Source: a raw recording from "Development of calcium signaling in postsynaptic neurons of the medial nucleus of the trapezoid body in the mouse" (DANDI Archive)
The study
The authors image calcium in neurons of the medial nucleus of the trapezoid body (MNTB), an auditory brainstem relay, in slices from mice aged one day to three weeks (hearing starts at about day 12), while giving transmitter receptor agonists or trains of electrical stimuli.

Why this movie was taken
It is one of many recordings made to compare receptor-driven calcium signals across ages; it was not picked for what it shows. Female mouse, postnatal day 21; AMPA, an agonist of AMPA-type glutamate receptors, is applied, but time and dose are not stored. Widefield GCaMP, brighter as calcium rises. Left: fluorescence at fixed contrast, not corrected for bleaching. Right: change from the first 40 s, roughly corrected for bleaching using the last 40 s, lightly smoothed, background not subtracted; dark grey is no change, black -8%, white +24%. Motion is not corrected: paired light and dark edges suggest movement, slowly darkening cells may be bleaching, bands or uniform shifts may be optical. 100 frames, every second raw frame, about 6 s apart, 0 to 594.8 s; pixels binned 4x4. Scale not recorded; orientation may be altered.

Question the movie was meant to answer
Does calcium in MNTB cells at this age change during the AMPA recording, and if so when, where and in which cells?

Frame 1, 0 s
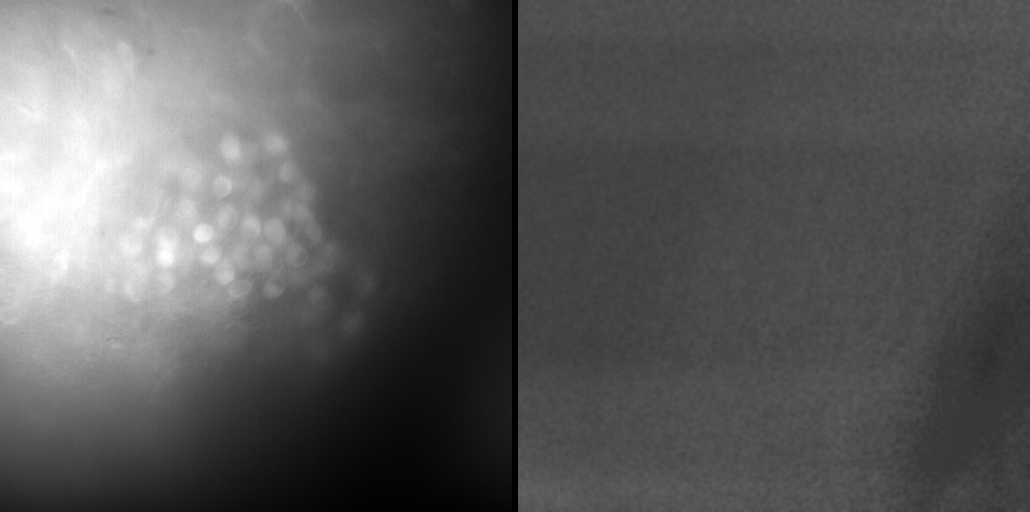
The cells in focus are probably principal neurons of the MNTB, a few dozen round cell bodies packed into a cluster. In the intact brainstem, each is driven mainly by one giant glutamatergic terminal, the calyx of Held, from a globular bushy cell of the opposite cochlear nucleus. Fast AMPA receptors turn each calyceal release into a precisely timed spike, and the neuron sends glycinergic inhibition to nuclei that compare sound between the ears. At P21, about nine days after hearing onset, this relay is near maturity.

Bath AMPA bypasses the calyx and opens the receptors directly. Calcium could then enter through calcium-permeable AMPA receptors or through voltage-gated channels opened by depolarization, while potassium channels, buffers and pumps limit the rise. GCaMP sums these effects and cannot separate the routes.

The neurons now appear to be at baseline, since no cell body stands out in the change map. Their resting brightness is uneven, with a few much brighter than their neighbours, which may reflect GCaMP expression, depth or resting calcium. Some look like rims or crescents around a dimmer centre, probably cytoplasmic indicator around the nucleus. The broad glow beside the cluster is probably out-of-focus labelled tissue, and will dilute fractional changes in the cells.

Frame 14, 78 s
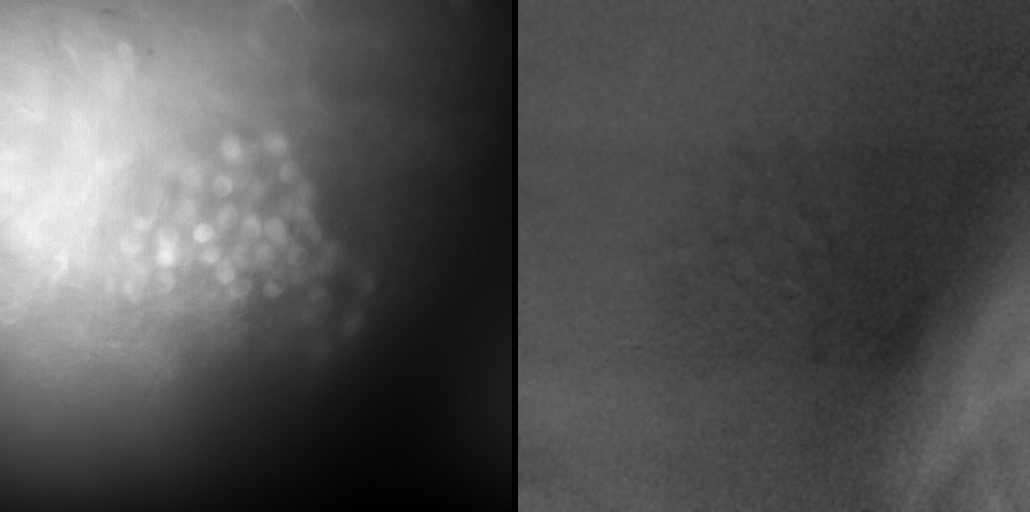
The principal neurons are still holding calcium near rest: over 78 s no cell body brightens in the change map, and the brighter and dimmer cells keep their ranking. From about 54 s the cluster shows faint mottling, with small light and dark edges around the cell bodies, on a slight overall darkening. That fits a small tissue shift plus bleaching better than a calcium signal, though a slight fall in calcium cannot be excluded.

The strongest change, a broad diagonal band that brightens steadily from about 36 s, lies in the dim region beyond the cluster, where no neurons are resolved. It is probably drifting out-of-focus light or tissue, exaggerated by the low baseline there.

AMPA may not yet have reached the slice. If it has, receptor current may be too small to raise GCaMP detectably; in mature MNTB neurons, low-threshold potassium channels are known to restrain depolarization. These frames cannot separate the two.

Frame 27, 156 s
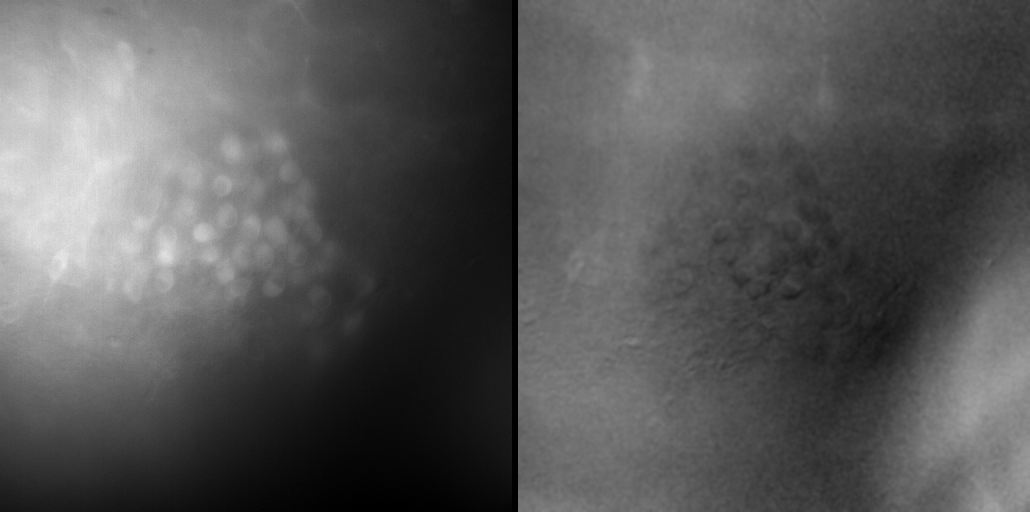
Calcium now begins to rise, mainly outside the clustered principal neurons. A first hint at 150 s becomes clear by 156 s: the tissue beside the cluster brightens diffusely, and two narrow streaks, a patch and a small looped, irregular structure stand out above it. These match structures faintly visible in the raw fluorescence, which itself rises, and they lack paired dark edges, so movement or a uniform lamp change explains them poorly. This is probably the start of an AMPA response in neuropil, axons, other neurons or glia. Astrocytes lie close against the calyx in MNTB (PMC5073128), and NG2 glia elsewhere carry calcium-permeable AMPA receptors (PMC3063786), but the cell type cannot be identified here.

Most principal neurons brighten only as much as the haze around them, about 2%, which is what out-of-focus light would add. One or two neighbouring somata near the middle of the cluster rise nearly 1% more than their surroundings, a possible first somatic response. Before this the cluster darkened, with stronger edges, through about 132 s, as tissue shift and bleaching would produce. If AMPA has arrived, calcium entry in most somata is still limited, perhaps by the low-threshold potassium channels known to restrain MNTB firing, or by strong buffering.

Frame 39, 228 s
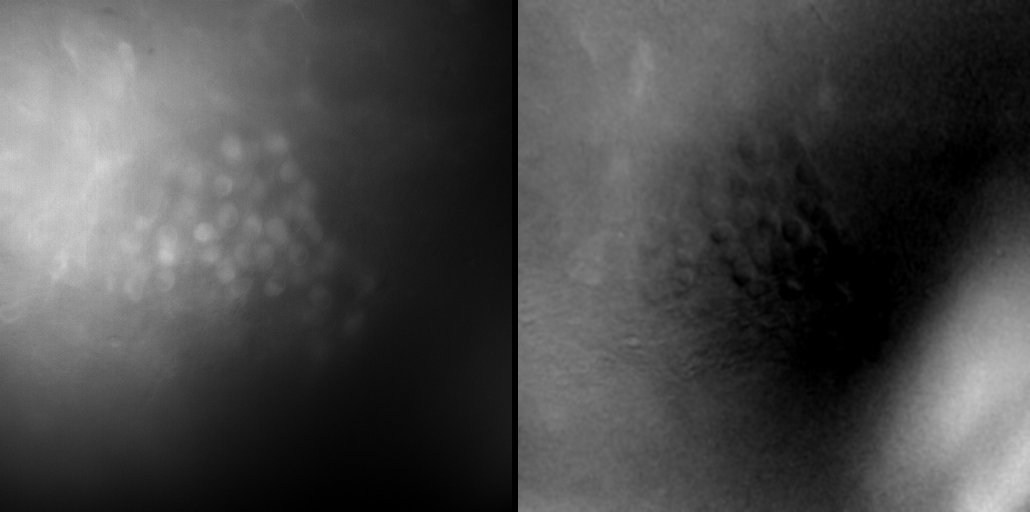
The calcium rise outside the principal cluster proves real. Raw fluorescence beside the cluster climbs about 5% between 150 and 174 s, several times the gain on the cluster's far side, and the light gathers in cell-like bodies with tapering processes, the streaks and the looped structure. A process-bearing body at the cluster's edge joins by 162-174 s. The diffuse part then fades through 228 s, while the bodies and loop keep most of their excess over the surroundings. Onset near 150 s also matches AMPA recordings from other mice in this set, at P8 and P14, so drug arrival is the likeliest trigger; glia, other neurons, axons or neuropil could carry it.

A few principal neurons respond individually. The one or two central somata that rose at 156 s peak about 1% above their surroundings at 162 s and are back by about 200 s. One bright soma nearer the glowing tissue jumps about 2% between 180 and 186 s and then decays over the next 40 s, as entry followed by pump-driven clearance would look. Diffuse light dilutes these values, so the cells' own changes are larger.

Most somata do not respond. Many now appear as dark discs, which bleaching of bright cytoplasm, focus drift or swelling explains better than a calcium fall.

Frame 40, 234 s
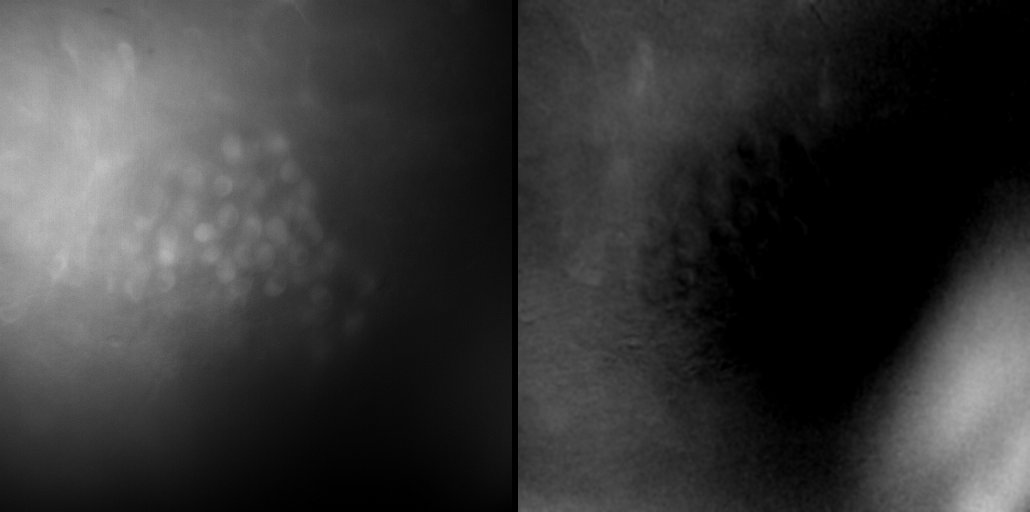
The principal neurons give no sign of a calcium response of their own here. Between 228 and 234 s the whole field loses several percent of its fluorescence within one roughly 6 s step: the cluster, the surrounding tissue and even the dim band with no resolved neurons all darken together. Calcium clearance in different cells should not be so synchronous, so a drop in illumination or another optical change is more likely, though a tissue-wide fall cannot be excluded from one frame.

The streaks and small irregular structure beside the cluster stay slightly brighter than their surroundings, so their relative signal survives. In the raw fluorescence, the neurons keep their positions and brightness ranking, with no sign of sudden swelling or loss of indicator. Much of the cluster now lies at the map's floor, where a small calcium change would be hidden.

This step does not resemble the earlier rise, which built over about 24 s and concentrated in cell-like structures. The diffuse glow is easily altered by light changes, so the local structures and single somata remain the better evidence for calcium.

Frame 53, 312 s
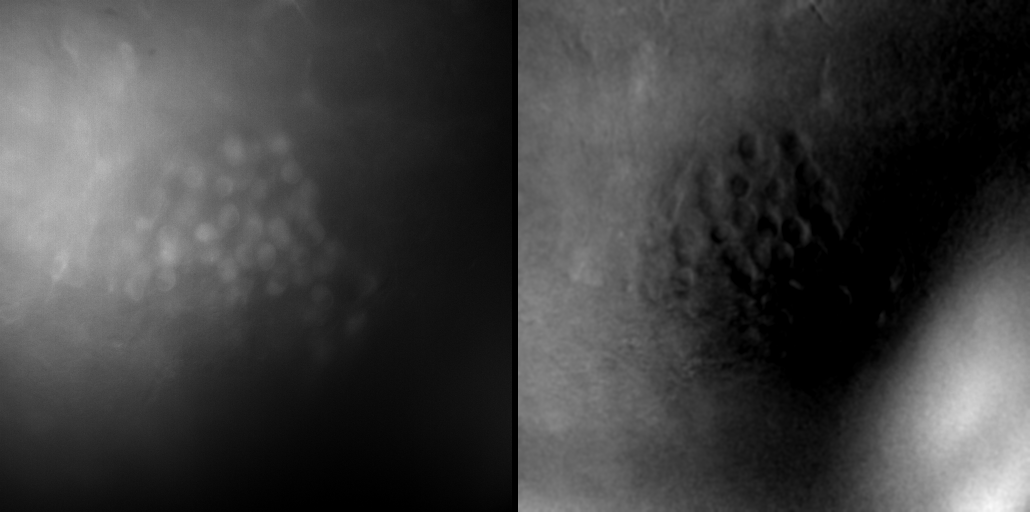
Most principal neurons still show no calcium response, even as the cluster partly emerges from the map's floor. The bright soma that jumped at 186 s has settled close to its earlier level. Many cell bodies remain darker than the tissue between them, and their light and dark edges sharpen from about 258 s. In the raw fluorescence the cells move together by a fraction of a cell width while keeping their brightness ranking, so the slice is probably drifting. The small bright flecks at the cluster's dim flank fit displaced cell edges better than newly active cells. One large soma near the middle gains about 1% over its surroundings from about 288 s, but among so many drifting edges this is only a candidate.

The surrounding tissue and the band beyond the cluster brighten slowly and together in the change map, yet raw fluorescence does not rise and even dims slightly. This is probably overcorrected bleaching, not renewed calcium entry.

The looped irregular structure and the process-bearing bodies hold nearly the same excess over their surroundings that they gained at 156-174 s. Since that excess appeared before the drift and does not grow with it, sustained calcium, perhaps in glia, is likelier than displacement. The thin streak newly emerging at the cluster's edge could still be drift.

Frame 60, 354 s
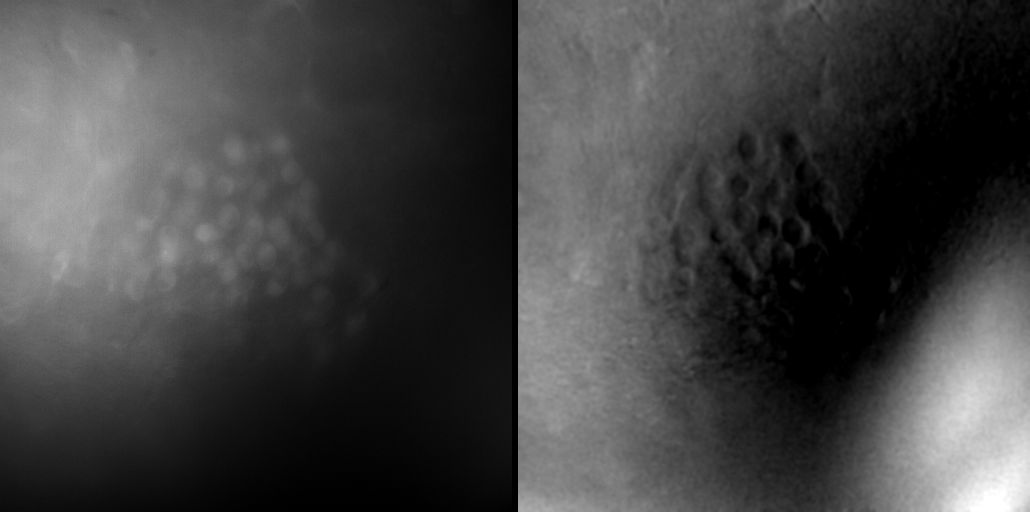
Most principal neurons pass another 42 s without a visible calcium response. Neighbours keep their brightness ranking in the raw fluorescence, and the dark discs and edges in the change map hold almost the same pattern, so the slice has probably settled in its shifted position. One large soma near the middle of the cluster is a possible exception: its excess over its surroundings reaches about 2% at 324-336 s and begins to fall by 348 s. The edges around it stay nearly fixed meanwhile, so a slow calcium rise and recovery in one cell fits better than further drift, although the change is small.

The cluster, the tissue beside it and the band beyond it all lighten slightly in the map while raw fluorescence keeps falling. Overcorrected bleaching, as I suggested earlier, is enough to explain this shared trend.

The looped structure and the process-bearing bodies stay bright without clear growth. Sustained calcium in glia or other cells therefore remains the likelier reading, which would mean that these cells clear it much more slowly than the somata that recovered within a minute.

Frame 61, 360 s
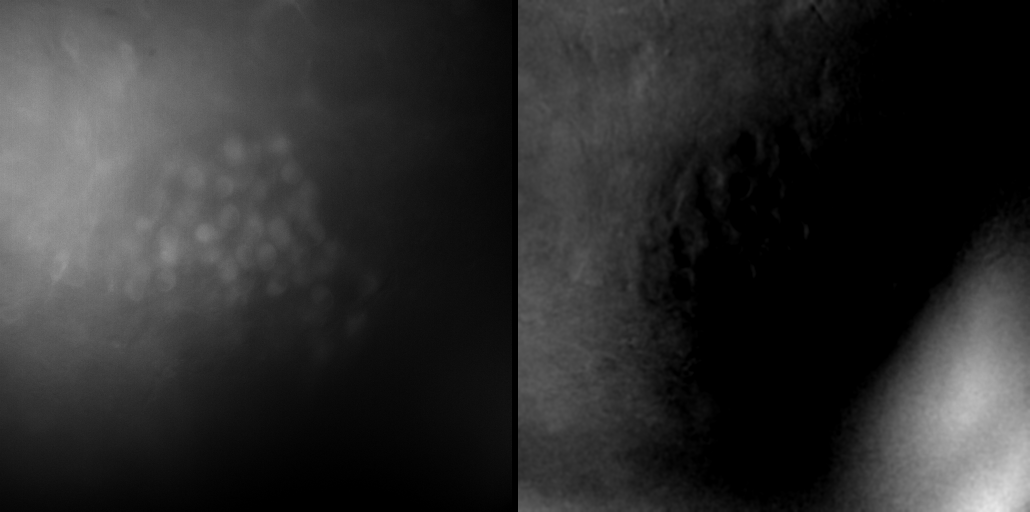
The principal neurons probably did not change calcium here. Between 354 and 360 s the cluster, the neighbouring tissue and the band beyond it all lose several percent of fluorescence in one step of about 6 s, with no front crossing the slice and no cell leading. Pumps and exchangers clearing calcium from neurons, axons and glia would be expected to act at different rates, and a spreading depolarization should travel as a wave with a calcium rise. A second fall like the one at 234 s makes unstable illumination or another optical change the best explanation, though one frame cannot exclude a tissue-wide fall.

In the raw fluorescence, the cell bodies keep their positions, outlines and brightness ranking, which argues against abrupt swelling or indicator loss. Most now lie below the map's floor, so from here a somatic response must be sought by comparing each cell with its neighbours in the raw fluorescence. The streaks beside the cluster dim with their surroundings, so they show no independent calcium change. The repeat shows that whole-field steps are optical here, but they leave the cell-shaped rise of 156-174 s intact.

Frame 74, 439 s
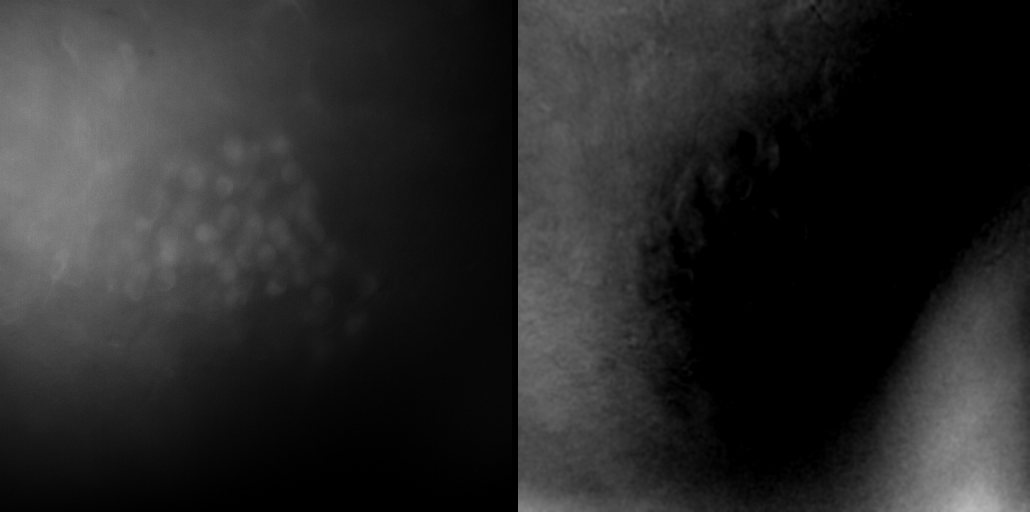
Individual principal neurons now raise calcium, one after another. From about 366 s two neighbouring somata on the cluster's dim side brighten, and by 397-409 s they stand about 4% and 3% above their earlier level relative to nearby tissue. Their raw fluorescence rises while the cells around them keep fading. Both then decline slowly, and from about 427 s at least four other somata, scattered through the cluster, brighten by about 2% by 439 s, with one or two weaker ones. Whole round cells or their bright crescents light up without paired dark edges, and the cells move by only a few hundredths of a cell width, so drift cannot explain them. The small crescents that surface in the change map and sink when the cluster darkens at 427 s include the first two cells.

Rises over about 30 s, staggered between neighbours, suggest that each neuron crosses its own threshold, perhaps as depolarization opens calcium channels or clearance falls behind. Sustained AMPA is the likely cause but its timing is not recorded. Diffuse light dilutes these values, so the true changes are larger.

Other changes look optical: the cluster's edge and surrounding tissue lighten together by bleaching overcorrection, and the band beyond the cluster loses much of its brightness within about 12 s by 439 s.

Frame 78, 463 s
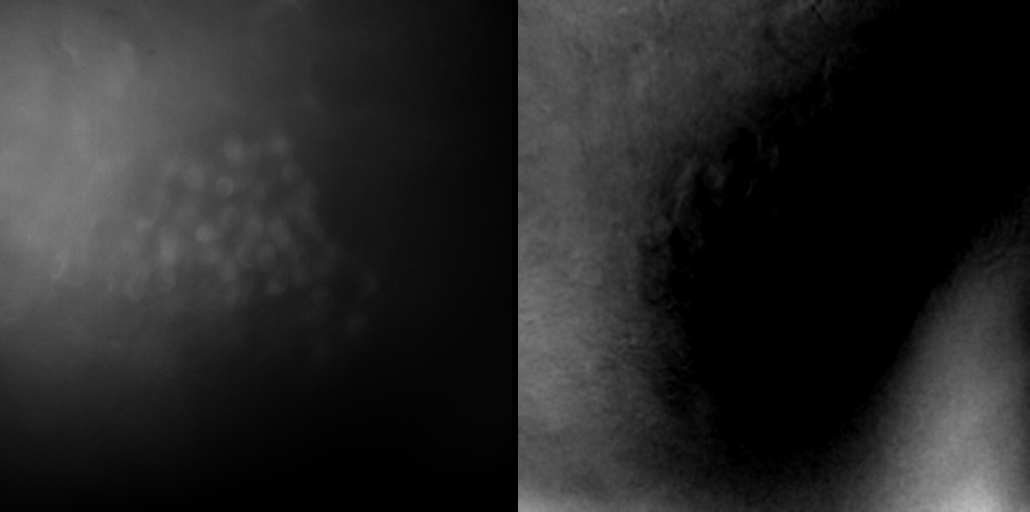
The recruited principal neurons are now at or near their calcium peaks. Of the four somata that began to rise at about 427 s, one is still climbing and stands about 2.5% above its earlier level relative to nearby tissue at 463 s; one peaks at 445 s and holds most of its gain; two level off and begin to fall. The first two cells, which peaked at about 400 s, continue a slow decline to roughly half their peak. Cells at different stages side by side argue against a shared optical change and for calcium entering and being cleared at each neuron's own pace.

Most of the cluster lies below the map's floor, so these rises are seen only by comparing each cell with its neighbours in the raw fluorescence. Most other resolved somata show no such change, so only a minority of the neurons is responding. Differences in potassium conductance, receptor number, buffering or health in the slice could decide which ones do.

The band beyond the cluster brightens slightly at 445 s and then slips back, so the loss I noted up to 439 s has not continued as a steady decline. Variation this small, in a region without resolved cells, carries no evidence of calcium entry or removal.

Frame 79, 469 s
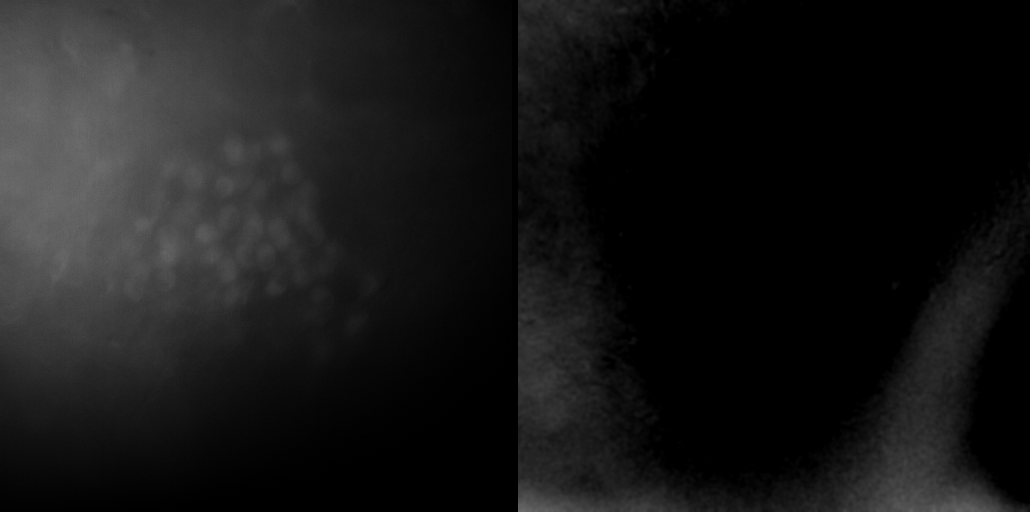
The principal neurons probably did not lower their calcium here; their cell bodies lose light along with everything around them. Between 463 and 469 s, in one step of about 6 s, the cluster, the neighbouring tissue and most of the band beyond it dim together, and the loss is plain in the raw fluorescence. No front crosses the slice and no cell leads, whereas calcium clearance by neurons, axons and glia should differ in rate. The recently activated somata mostly keep their excess over their neighbours through the step, and the latest to rise is still at its peak, which also argues against a general clearance. The cell bodies keep their positions and outlines, so sudden swelling or loss of indicator is unlikely.

This is the third such fall, after 234 and 360 s, and it is uneven: the cluster loses about 4%, the glowing tissue beside it about 9%, and the far corner beyond the band, without resolved cells, more still. The light is probably changing in distribution as well as strength, perhaps through lamp, focus or bath-level changes. The cluster now lies below the map's floor, so the map hides the somatic signals that the raw fluorescence still carries.

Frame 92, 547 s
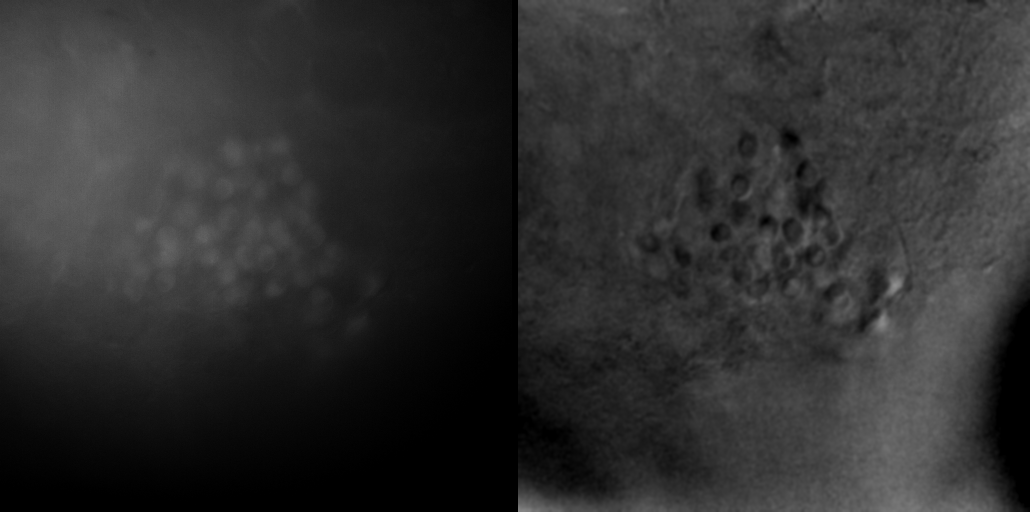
A few more principal neurons raise calcium while the optics jump around them. Between about 487 and 511 s at least three somata in the cluster brighten by roughly 2% relative to nearby tissue, already visible by 499 s in steady frames; among them is probably the central soma that rose briefly at 156 s. By 547 s two of the new ones have begun to fall back, and the last of the 427 s group is also declining. Staggered rise and slow recovery continue the pattern seen since about 366 s and fit entry followed by clearance in single cells.

The field-wide changes are optical. The tissue darkens further to 481 s, then by 493 s the cluster is about 3% brighter than before the 469 s fall, while the glowing tissue beside it stays about 10% dimmer. Light has been redistributed, with no lasting loss of indicator needed, and another jump at 505 s redraws the cell edges, so small somatic changes across that frame are uncertain.

From 523 to 547 s the map lightens slowly though raw fluorescence does not rise, as overcorrected bleaching would produce. Many somata stay darker than the tissue between them. Two bright patches at the dim flank border dark edges and rise in steps at 481 and 505 s, which suggests displaced cells.

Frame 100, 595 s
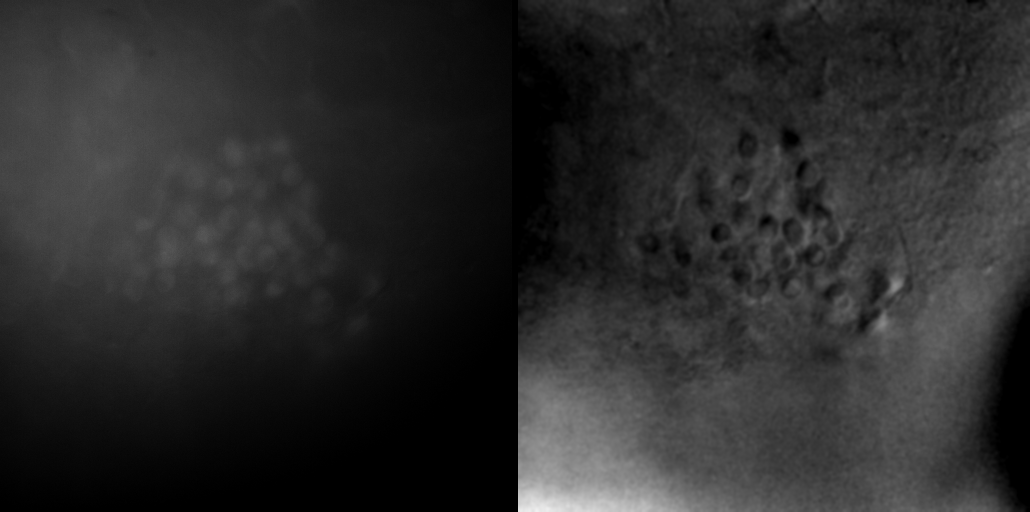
The principal neurons end the recording with calcium returning toward earlier levels in the cells that rose last, and no further somata join. Two of those that brightened at about 487-511 s fade through the interval, one almost completely. The central soma that rose with them declines less. The dark-disc pattern of the other cells holds.

Through 577 s the cluster and its surroundings lighten slightly together in the map; between 577 and 589 s the glowing tissue beside the cluster darkens, in raw fluorescence too, while the dim region below it, without resolved cells, brightens broadly. Calcium entry could brighten neuropil, but such smooth, opposite changes over a region far larger than any cell fit a redistribution of illumination or out-of-focus light better; low baseline exaggerates the bright part. This step also falls within the last 40 s used for bleaching correction, so it may have biased slow trends earlier in the map.

The recording therefore holds two kinds of calcium signal: a rise in process-bearing cells and neuropil from about 150 s, and slow, staggered rises in a minority of principal neurons, mostly from 366 s. Low-threshold potassium channels and strong buffering could explain why most somata stayed silent, and a small response in them could have been missed.

